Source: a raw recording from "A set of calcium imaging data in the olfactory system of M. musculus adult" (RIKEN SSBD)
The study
In vivo two-photon GCaMP imaging of olfactory sensory neurons (OSNs) and mitral/tufted cells, comparing activity during nasal airflow (natural breathing, artificial sniffing or continuous flow) and during odors at several dilutions.

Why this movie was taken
It is trial 1 at airflow rate 100 (probably mL/min) in field anterior2, one of a series of repeated trials at rates including 50, 100, 200 and 300. It shows OSN axon terminals in olfactory bulb glomeruli of a living mouse; the GCaMP variant is not recorded. Both panels show the same 509 x 509 µm field (1.99 µm per pixel). Left, gray: fluorescence, fixed contrast, lightly smoothed. Right: dF/F against the mean of 0-9 s, 4 µm blur: black no change, red +12%, yellow +32%, white +60% or more, blue -10%, cyan -20%. There are 104 frames, 0.429 s apart, as a 3-frame running mean, from 0.0 to 44.2 s of a 45 s recording. Stimulus times are not recorded; onset near 13 s is only inferred from other sampled trials, and the offset is unknown. Motion and bleaching are not corrected and detector offset is not subtracted. The scan is too slow to resolve sniffs; fast flicker or banding may be aliasing.

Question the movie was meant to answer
Does the calcium signal in OSN terminals change during nasal airflow at this rate, and if so where and when?

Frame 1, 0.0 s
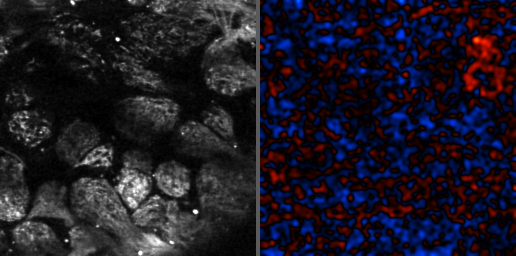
The axon terminals of olfactory sensory neurons fill the glomeruli of this living mouse's olfactory bulb, and GCaMP reports their calcium. From other work, neurons expressing the same odorant receptor send their axons to the same few glomeruli, so each rounded compartment, here roughly 60-120 µm across, is largely one receptor channel. Spikes arriving from the nose open presynaptic calcium channels, and the calcium entry releases glutamate onto mitral/tufted and periglomerular cells. Streaming fibres between and above the compartments are probably axon bundles of the olfactory nerve layer. The darker gaps would hold unlabelled juxtaglomerular cells and vessels.

The experiment asks whether airflow alone drives these terminals. In other rodent recordings about half of glomeruli show airflow responses in their sensory axons, and receptor types differ in mechanosensitivity [PMC13116878], although traces of odor in the air could also excite them.

The system is now in its pre-stimulus state. Most glomeruli sit near their own baseline, with only fine positive and negative mottling that ignores their borders and is mostly noise. Their unequal resting brightness probably reflects axon density and GCaMP level as much as calcium. One large glomerulus, beside the converging fibres, is the exception: its terminals average about 4% above their 0-9 s mean, with patches near 10%, perhaps from spontaneous or breathing-driven input, though tissue motion could contribute.

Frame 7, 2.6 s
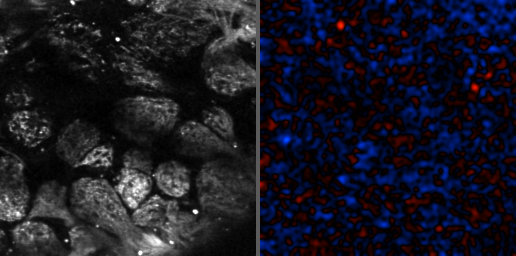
The one active glomerulus, beside the converging fibres, has returned to its baseline, so its terminals were at the tail of a short calcium transient when recording began. The rise still fills the compartment at 0.4 s, breaks into patches by 0.9 s, and is nearly gone by 1.7 s. This decline probably combines calcium extrusion and buffering in the terminals with GCaMP's own slow release of calcium, and the frame averaging blurs its true rate.

The signal stayed within one glomerulus while the anatomy held still, which favours input to one receptor channel over tissue motion or a field-wide bleaching step. Spontaneous firing, a breath or a trace of odor could each have supplied that input.

Elsewhere the terminals stay near baseline. A weak dip of under about 10% near the neighbouring pair of glomeruli spreads past their borders and fades, so I would not call it inhibition. No field-wide drive is visible yet.

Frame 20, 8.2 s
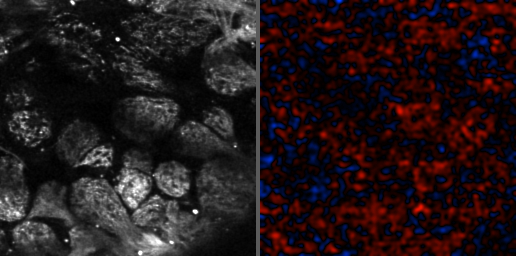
Many terminals drift from slightly below their 0-9 s mean to slightly above it, changing sign between 5.1 and 6.4 s, well before the inferred airflow onset near 13 s. The rise is only about 2-4%, too small to show clearly in raw fluorescence. By 8.2 s it is strongest over the large central glomerulus, the pair beside it and the small round one below, but it also crosses the dark gaps.

Slightly more calcium entry in several receptor channels, perhaps from breathing or spontaneous firing, could explain the glomerular part. A small focus or brightness change could explain the spread into the gaps, so I would not call this an airflow response.

Because the baseline averages both phases, the earlier dips were probably this rise seen from its low side. The previously active glomerulus dips about 2% near 6 s and is back at its baseline by 8.2 s, lagging its neighbours. Its opening transient was too small and short to shift its reference by more than about half a percent, so slightly less tonic input or a local focus change is likelier than a reference effect; neither amounts to clear suppression.

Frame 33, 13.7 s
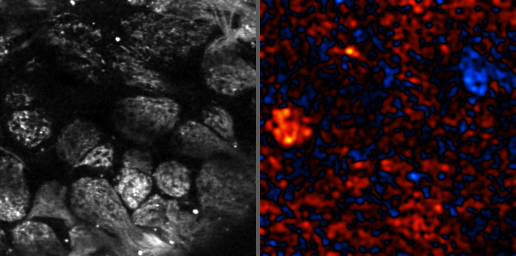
One receptor channel now switches on. Terminals in the round, coarsely netted glomerulus at the field's edge rise to about 10-20% above baseline, with spots near 30%. They were neutral through 13.3 s, and by 13.7 s the rise fills the compartment and stops at its border while the anatomy stays put. That points to convergent sensory axons firing together and calcium entering their terminals, rather than to motion. The timing fits the inferred airflow onset, so pressure-sensitive sensory neurons or a trace of odor in the stream could be the source. A small focus within the netted axons above also brightens, perhaps part of a glomerulus only grazed by this plane.

Neighbouring glomeruli keep only the weak, diffuse drift, so the drive is selective.

The glomerulus beside the converging fibres falls at nearly the same moment. A shallow dip of 2-3% at 9.9-11.2 s had almost closed by 12.0 s; from 13.3 s its terminals sink again, to about 4% below baseline on average and nearly 10% in patches. The second fall therefore coincides with the onset, although the first shows that this compartment also wanders on its own. Reduced spontaneous input, presynaptic inhibition or a local focus shift could contribute.

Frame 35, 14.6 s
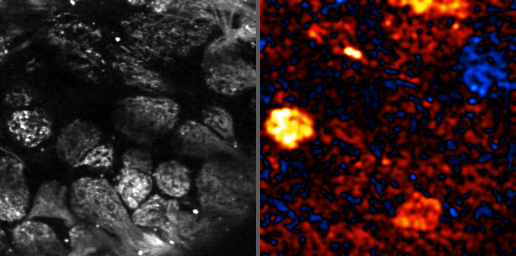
The airflow-timed drive now recruits more receptor channels. Calcium in the terminals of the coarsely netted glomerulus climbs from about 10-20% to roughly 20-60% above baseline, a rise over nearly a second that suggests continued firing, with GCaMP integrating successive bursts. By 14.2 s a second compartment, below the small round glomerulus, emerges from the diffuse drift, and a third brightens at the field edge near the upper axon meshwork. The first reaches about 10-16%, while the edge one averages 20% and reaches about 40% in places.

The later appearance of these channels could reflect weaker input, slower recruitment in the nose or merely later detection, since frame averaging blurs lags this short.

The small focus in the netted axons strengthens to the 60% ceiling of the map, and probably beyond it, without spreading, so it is a real local response, probably a grazed glomerulus or axon fascicle. Most other glomeruli stay near baseline, so the drive remains selective. The glomerulus beside the converging fibres keeps sinking gently, to about 5% below baseline, as the others rise; airflow-linked suppression is therefore possible, though a fall this small could also be drift.

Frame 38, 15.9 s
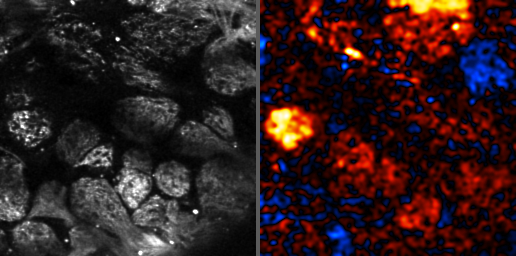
The airflow-timed activity is redistributing among receptor channels rather than rising everywhere. Terminals at the field edge beside the upper axon meshwork strengthen from about 20% to 30-50% above baseline, and the meshwork below joins at about 10%, so more of its axons are probably firing. Meanwhile the netted glomerulus peaks at 14.6-15.0 s, near 39% on average, and has already lost about a fifth of that rise, and the one below the small round glomerulus fades a little. Sensory adaptation could make calcium entry sag this early; so could presynaptic inhibition through GABA-B and D2 receptors, known from other work on these axons [PMC7335155].

The small, densely labelled glomerulus of the pair left of centre emerges from 15.0 s at about 8-12%, with a fainter diffuse rise around it, so weaker or slower channels are still being recruited.

The low glomerulus beside the converging fibres becomes more uniformly negative, at about 6%. A second compartment, at the lower edge, starts to fall at about 15.4 s and is 6% below baseline by 15.9 s, some two seconds after the first rises. In repeat trials of this field the same compartment falls with the same delay, so this is a reproducible decrease rather than noise. Loss of tonic input, presynaptic inhibition, or blood volume or focus changing above it could each produce it.

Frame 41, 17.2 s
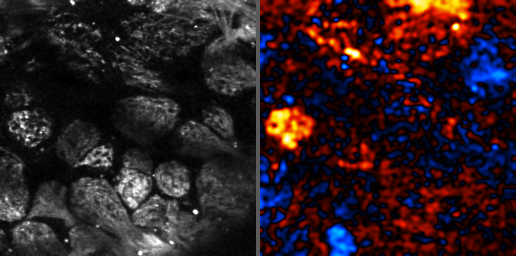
The response is already past its peak, with weaker channels fading most. Calcium in the netted glomerulus has dropped to about 24% above baseline on average, roughly three-fifths of its peak two seconds earlier, while the field-edge terminals ease only from about 32% to 27% and the small axon focus stays at the ceiling. Terminals below the small round glomerulus fall from about 10% to patches barely above the diffuse background, and the small, densely labelled one keeps only about 4%, mostly along its lower border. An early sag under steady drive is typical of sensory adaptation, which other work places mainly in the nose rather than in the terminals [PMC4585128], although feedback inhibition within each glomerulus could add to it.

Three compartments sink together: the one at the lower edge, now about 13% below baseline, the one beside the converging fibres, about 7%, and, newly, the large one below the netted glomerulus, about 3-4% with patches near 8%. All three decline after the first rises, so they look like part of the same episode. Loss of spontaneous input, presynaptic inhibition or local focus change remain possible; calcium alone cannot separate them. The large central glomerulus and nearby gaps also slip slightly negative, so a small focus or position shift may contribute.

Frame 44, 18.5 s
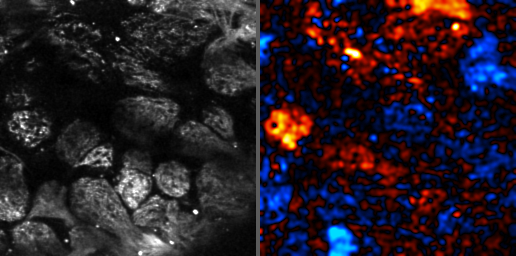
Airflow-timed activity keeps sagging rather than spreading. Terminals in the netted glomerulus average about 16-18% above baseline, less than half of their peak 3.5 s earlier, with spots near 50%; the field-edge terminals drop to about 20%, and the small axon focus stays near its ceiling. About five seconds after the inferred onset, these sensory neurons are probably still firing, but adaptation or presynaptic inhibition has removed much of the early calcium entry, and by different amounts in different channels.

The small, densely labelled glomerulus fills in again from its lower border by 18.0 s, at about 6-10%, so a real weak response looks likelier than an edge shift. Patches below the small round glomerulus also outlast the fading diffuse rise around them.

The lower-edge compartment deepens to about 16% below baseline, and the large one below the netted glomerulus to about 5%, with patches near 10%. The large central glomerulus turns slightly negative, by about 3%. The compartment-sized falls suggest reduced input or presynaptic inhibition in particular channels; the shallow central dip is within the range of slow drift in focus or brightness.

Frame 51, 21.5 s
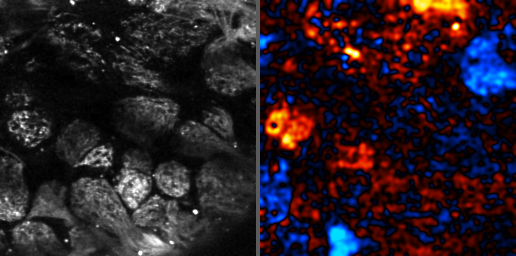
Decreases and increases now coexist as stable states in different receptor channels. Calcium in the glomerulus beside the converging fibres keeps falling, from about 8% below baseline at 18.5 s to 10-11%, with patches near 15%, across the whole compartment by 20.6-21.5 s; a weaker dip extends into the fibres. The persistent rises elsewhere make field-wide bleaching unlikely. The lower-edge compartment sits near -19%, close to the floor of the map, and the large compartment below the netted glomerulus holds near -5% up to its curved border. These axons have probably lost tonic input or are held down by presynaptic inhibition. Other work finds the GABA-B part of that inhibition largely confined to the glomerulus that generates it [PMC7335155], so it is harder to invoke where there is no rise; a local focus or blood-volume change remains possible.

The netted glomerulus has levelled off at about 14-16%, and the field-edge terminals at 20-25%, so drive to them probably continues with little further adaptation. The small axon focus stays strong.

The small, densely labelled glomerulus fades to a strip along its lower border by 19.3-19.7 s, then refills at about 10-15%, so its weak response waxes and wanes. Aliased breathing or slight movement could contribute. The large central glomerulus drifts back near baseline while a faint rise spreads across other compartments and gaps, as expected of drift.

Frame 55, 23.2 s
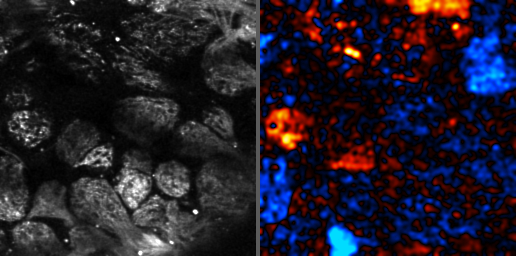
Calcium in the responding channels starts to ease again, about ten seconds after the inferred onset. In the netted glomerulus the inner half slips from about 13% to 9% between 21.9 and 23.2 s, while the outer half holds near 16% and one lower patch stays near 40-50%. Terminals in one glomerulus largely share a receptor, so this split probably reflects differences among axons in adaptation, local presynaptic inhibition or indicator level; a slight sideways shift of this part of the tissue, about half a micron here, could also exaggerate it. The field-edge terminals ease to about 20% and the small axon focus to about 40%, so the drive is weakening but has not ended.

The large glomerulus below the netted one keeps deepening slightly, to about 6-7% below baseline with patches near 10%, and the lower-edge compartment is at its lowest, about 20% or more below baseline. The decreases therefore persist for as long as the rises do.

The faint rise elsewhere reverses to slightly negative across glomeruli and gaps alike, which suggests drift in focus or brightness rather than synaptic inhibition. The glomerulus beside the converging fibres stays about 11% low, with a weaker dip reaching up into the fibres.

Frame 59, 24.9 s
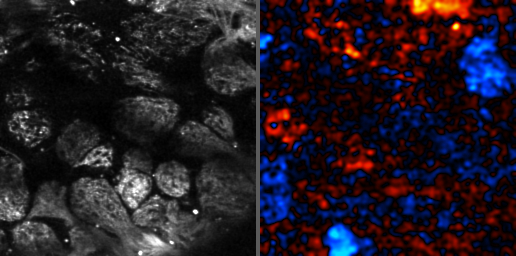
Several responding channels now lose calcium together, about ten to twelve seconds after the inferred onset. Terminals in the netted glomerulus fall steadily, from about 14% to 5% above baseline on average, their strongest patches dropping to 15-20%. The outer part that held up earlier now follows the inner half, so that split was probably a staggered decline within one channel. The small axon focus falls from about 40% to 20%, and the small, densely labelled glomerulus shrinks to weak patches.

Sensory firing is probably dropping, with calcium extrusion and GCaMP unbinding setting part of the pace. The lower-edge compartment also turns back toward baseline, from about -20% to -15%, and the low glomerulus below the netted one eases slightly. Rises and falls relaxing together would fit the airflow ending. In repeat trials of this field, at this and other flow rates, the netted glomerulus and small focus collapse at this same time, about 24-25 s, whatever their earlier sag, which favours a common stimulus offset at roughly 23-24 s over adaptation. The field-edge terminals lag, still near 20% with patches at 30-40%, and the glomerulus beside the converging fibres stays about 10% low.

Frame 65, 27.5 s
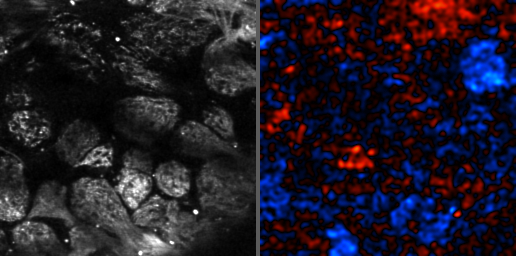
The airflow-timed response is almost over, now including the channel that had held out. Calcium in the field-edge terminals falls from about 19% to 9% above baseline, mostly by 26.2 s, and the rise becomes more diffuse. The small axon focus is lost by about 26.6 s, and the netted glomerulus retains only weak patches. This broad decline, at the same time as in repeat trials, favours airflow ending; the edge terminals' lag of one to two seconds recurs in most repeats, so it probably belongs to that channel.

The small, densely labelled glomerulus does the opposite, refilling to about 10% from 25.3 to 26.6 s, with spots near 20%, and staying up. In repeat trials it responds strongly to faster airflow and can stay raised after the other channels fall, so a slow or outlasting response is at least as likely as breathing or spontaneous firing.

The compartment below the small round glomerulus, excited earlier, now dips by about 3%. An after-inhibition is possible, but a paired rise and fall at a bright spot beside it indicates a slight tissue shift, so I would not call it suppression.

The lower-edge compartment continues recovering, to about 8% below baseline, while the glomerulus beside the converging fibres stays near -9 to -11%, so the two decreases end on different schedules.

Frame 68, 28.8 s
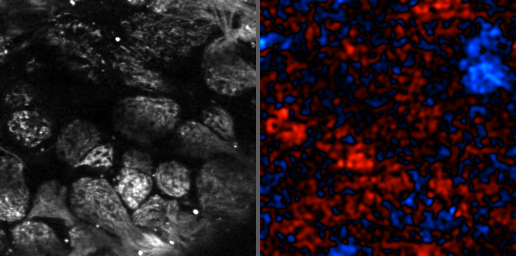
The broad airflow-timed response stays low, but a small remnant persists in one responding channel. Calcium in the field-edge terminals slips further, from about 8% to 4-5% above baseline. The netted glomerulus partly refills from 27.9 s, to about 5-6% on average, with its lower inner part joining the outer patches at 10-15%. Some of its axons probably still fire, driven by breathing, residual odor or rebound after the flow. The small, densely labelled glomerulus holds at about 8-10%.

A lift of a few percent spreads over the lower glomeruli and the gaps between them, which suggests focus or brightness drift more than a new sensory volley, and it may account for about half of the netted rise. The dip below the small round glomerulus dissolves with it, further weakening the case for after-inhibition, and the lower-edge compartment is back within a few percent of baseline.

The glomerulus beside the converging fibres stays about 9% low against this lift, so its deficit is local: reduced input, presynaptic inhibition or a local focus change.

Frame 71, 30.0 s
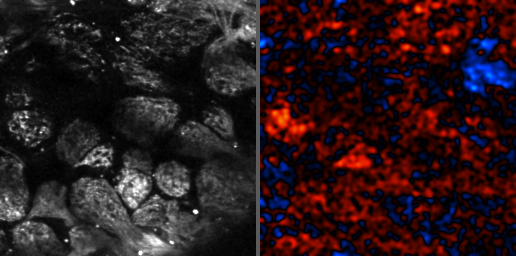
A subset of receptor channels climbs slightly on top of a small, field-wide lift. Calcium in the netted glomerulus reaches about 7-8% above baseline by 29.6 s and holds, strongest at about 15-20% in its outer, upper part, so some of its sensory axons are probably firing more, which supports residual or renewed drive over simple decay. The small, densely labelled glomerulus stays at about 8-10%, filling out its own wedge shape. The large central glomerulus gains about 5% on one side, and the axon meshwork brightens slightly from 29.6 s.

Breathing or lingering odor could supply this input. However, much of the weaker rise runs in scan-line bands across glomeruli and gaps, so brightness drift or aliased breathing probably contributes, and I would not call it a new sensory volley.

The lower-edge compartment has regained baseline. The glomerulus beside the converging fibres now starts to follow, from about -9% to -6% between 28.8 and 29.6 s, so both decreases reverse after the drive fell, one a few seconds behind the other. A shared trigger with different recovery times would explain this; separate causes remain possible.

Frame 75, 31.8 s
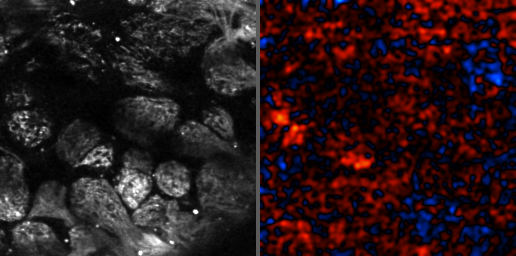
The longest-lasting calcium deficit is lifting. Terminals in the glomerulus beside the converging fibres go from about 6% below baseline at 30.0 s to fragments from 30.9 s, and by 31.8 s the compartment is within about 2% of baseline, with its deepest remnant on one side. The lift elsewhere is not growing, so this recovery is local: tonic sensory input may be returning, or presynaptic inhibition easing. In repeat trials the same glomerulus dips less during the flow and then, over these same seconds, usually climbs well above its baseline. The recovery here may therefore include a late rise in this channel rather than only release from suppression.

The netted glomerulus keeps two foci near 20%, so some of its axons probably still fire. The small, densely labelled glomerulus shrinks from its full wedge to a patch along its lower border, and the one-sided rise in the large central glomerulus persists at about 5%, as expected of weak, fluctuating input or drift.

The lower-edge compartment stays a few percent above its baseline, so its recovery holds.

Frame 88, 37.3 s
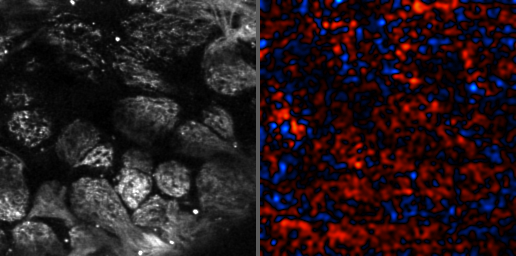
A late rise passes through the small, densely labelled glomerulus, then its terminals return nearly to rest. Their calcium climbs from about 8-10% to 14% above baseline on average, with one spot near 40%, and fills the wedge-shaped compartment at 34.3-34.7 s. By 36.5 s only that spot stands out, and by 37.3 s the compartment is near 4%. Its total fluorescence rises and falls while its neighbours barely change, and displacement within the compartment would leave that total unchanged, so convergent axons firing together explain it better than movement. In repeat trials this glomerulus also stays raised and fluctuating long after airflow onset, so the source could be an outlasting response as well as breathing or spontaneous firing.

The netted glomerulus holds about 7-8%, with spots near 25%, through 35.6 s, then fragments. A dip opens inside it beside remaining rises, so slight tissue movement now mixes with its falling calcium.

The deficit beside the converging fibres shrinks to a patch by 34.3 s and is gone by 36.5 s, supporting recovery of tonic input, release from inhibition or a late rise in this channel. Banded changes across the lower glomeruli and gaps probably reflect drift or aliasing.

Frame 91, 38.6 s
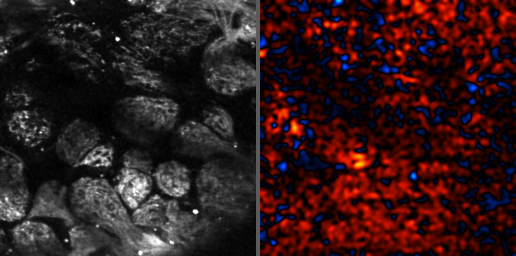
The small, densely labelled glomerulus fires again within about a second of its previous rise fading. Mean calcium in its terminals climbs from about 4% at 37.3 s to 14% above baseline by 38.6 s, with two foci near 30%, strongest in the half nearer the small round glomerulus. Neighbouring glomeruli gain only a few percent over the same second, and the fluorescence summed over the compartment rises too, so most of this is calcium rather than terminals moving. Repeated rises in this one compartment suggest bouts of shared sensory input, perhaps from breathing, spontaneous firing or a fluctuating outlasting response. A small dip just outside its border shows that slight movement shapes the pattern of foci.

A lift of a few percent also spreads across the lower glomeruli, the gaps and the upper axon meshwork, erasing the negative bands between them. Because it ignores compartment borders, a focus or brightness change explains it better than a new volley.

The netted glomerulus keeps patches near 20-30%, but averages only about 5%, and its internal dip shrinks, so that dip was probably movement. The glomerulus beside the converging fibres stays around baseline, so its recovery holds.

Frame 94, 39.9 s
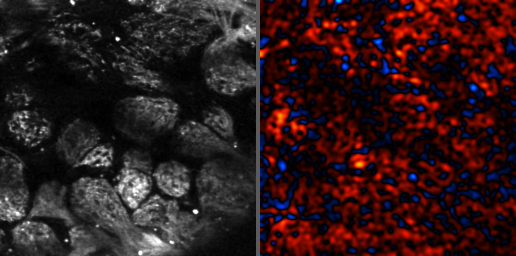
The second bout in the small, densely labelled glomerulus is ending, so its sensory axons are probably firing less. Mean calcium falls from about 14% to 9% above baseline, retreating first from the weaker surround: by 39.1 s the rise has shrunk from most of one half to two foci. By 39.5 s the upper focus weakens, leaving one near 30% that barely changes to 39.9 s. That spot also outlasted the previous bout, so a few axons may keep their calcium high. The small dips flanking it fit bright terminals displaced by a few tenths of a micron, but a shift that small would alter the signal by only a few percent, so it sharpens the spot rather than creating it.

The diffuse lift across the lower glomeruli and gaps breaks up together, as expected of focus or brightness drift. The netted glomerulus stays patchily raised, at about 5% on average with spots near 25%, strongest now toward its outer side, so weak residual input there remains possible. The glomerulus beside the converging fibres holds near baseline.

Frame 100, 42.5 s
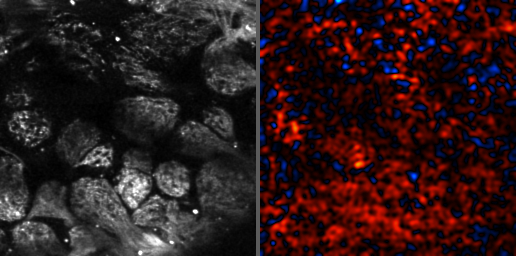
The terminals have settled near rest, with no new sensory volley, and only one receptor channel keeps a clear calcium excess. The netted glomerulus averages about 5% above baseline, little more than its neighbours. Its brighter part moves from the upper, outer axons to the lower, inner ones between about 40.3 and 41.6 s, with spots near 22%. Different axons of one channel may be firing in turn, but a slight tissue shift, with total signal nearly unchanged, fits this migration better.

The small, densely labelled glomerulus still averages about 9%, with a short row of foci near 25% flanked by narrow dips. A fixed dip at the edge of the small round glomerulus also persists, so bright terminals sit slightly off their baseline positions. That offset can account for the dips and the row's shape, but it should not raise the whole compartment, so weak continued input, or a small focus change, probably supplies the rest.

From 41.6 s a lift of a few percent spreads over the lower glomeruli and the gaps between them, again favouring focus or brightness drift. The glomerulus beside the converging fibres shows a small dip by 42.5 s, intermittent since 40.8 s, too local and unsteady to call renewed suppression.

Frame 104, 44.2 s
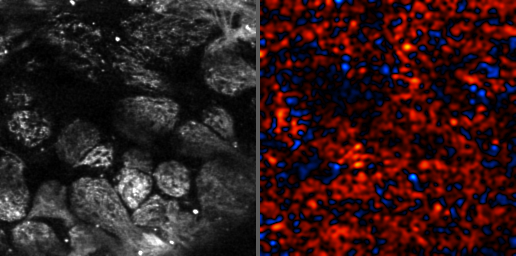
The terminals end the recording close to rest, with no new sensory volley. The small, densely labelled glomerulus holds about 11% above baseline by 42.9-43.8 s, with foci near 25-27%, then eases. Its terminals form a coarse mesh with dark holes, so the evenly spaced foci and the deepening dips between them partly reflect a slight displacement of that mesh, while the rise of the whole compartment suggests weak continuing input. The netted glomerulus keeps only patches near 20%, beside dips, and no net excess over its neighbours.

The lift over the lower glomeruli breaks up by 44.2 s while the upper meshwork brightens, and shallow dips grow in dark gaps with few terminals. This mottling is probably drift and noise. A small dip persists beside the converging fibres without refilling the compartment.

In this trial, the clearest airflow-timed response is therefore selective: a rise near 13-15 s in the netted glomerulus, field-edge terminals and small axon focus, and a slower fall at the lower edge, mostly reversed by 24-30 s. Repeat trials of this field show the same channels changing at the same times, which strengthens the link to airflow; recorded stimulus times and a no-flow trial would still be needed to prove it.

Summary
Sensory neurons sharing a receptor converge on the same glomeruli, so GCaMP in their terminals reports presynaptic calcium channel by channel. At 0.0 s one glomerulus, beside the converging fibres, was finishing a brief calcium transient of about 4%; the rest were near baseline. From about 13.7 s the netted glomerulus switched on, averaging nearly 40% by 14.6-15.0 s. Field-edge terminals and a small focus within the netted axons joined, while most glomeruli barely changed. The netted rise lost more than half its height by 18.5 s, probably by sensory adaptation with some presynaptic inhibition, then levelled near 15%; the field-edge terminals and focus sagged less. All three mostly declined between 23 and 27 s.

Calcium fell in other channels over the same episode. A lower-edge compartment fell from about 15.4 s, reached about -20%, and recovered between 24 and 30 s. The glomerulus beside the converging fibres fell from about 13.3 s to -11% and recovered around 29-36 s, and the large one below the netted glomerulus fell about 5-7% from 17 s. The small, densely labelled glomerulus rose weakly and repeatedly to the end. Late changes elsewhere mixed residual activity with drift and slight movement.

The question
The answer is yes for this field, with limits. Terminal calcium changes in step with the inferred airflow: it rises selectively in the netted glomerulus, the field-edge terminals and the small axon focus from 13.7 to 15.9 s, stays raised for about ten seconds, and falls by 27.5 s. The 15.9 s frame shows the pattern best against 0.0 s; 24.9 s shows its decline. Compartment borders and displacement below about one micron make movement an unlikely cause of these rises. Five other trials of this field, at rates 50 to 300, show the same three rises starting near 14 s, with the netted glomerulus and focus falling near 24-25 s, and more glomeruli joining strongly at 300. The lower-edge decrease also recurs in all of them, about two seconds after onset, so it is tied to the same event. Attribution to airflow still rests on inferred stimulus times without a no-flow trial, and the movie cannot separate mechanical drive from trace odor.

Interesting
First, some channels lose calcium while others gain it. The lower-edge fall is reproducible, but its cause is open: loss of tonic sensory input, presynaptic inhibition, or blood volume or focus changing above it. GABA-B inhibition of these axons is reported to be largely intraglomerular [PMC7335155], which makes it a weaker explanation where there is no rise. The glomerulus beside the converging fibres is less consistent: in repeats it dips less, and in three of five then climbs 20-40% above baseline from about 28 s. I am confident the falls are local, and unsure of their cause. A calcium-insensitive reference and Z-stacks would exclude optical causes; GABA-B and D2 blockers would test inhibition.

Second, the responding channels sag and end differently. The netted glomerulus peaks and sags early, and the field-edge terminals end one to two seconds after it in most repeats. Channels may differ in adaptation, which other work on prolonged odor places mainly in the nose [PMC4585128]. I am fairly confident in the order, less so in the mechanism. Logged flow, faster imaging and receptor blockers could test it.

Third, the small, densely labelled glomerulus rose repeatedly, most fully near 34.3 s. Its whole-compartment signal rises, which displacement cannot explain, and at higher flow it responds strongly and stays raised afterward. An outlasting response, breathing or spontaneous firing could each drive the late bouts. My confidence is moderate that they are calcium, and low about their source. Respiration recording and naris occlusion would separate these.

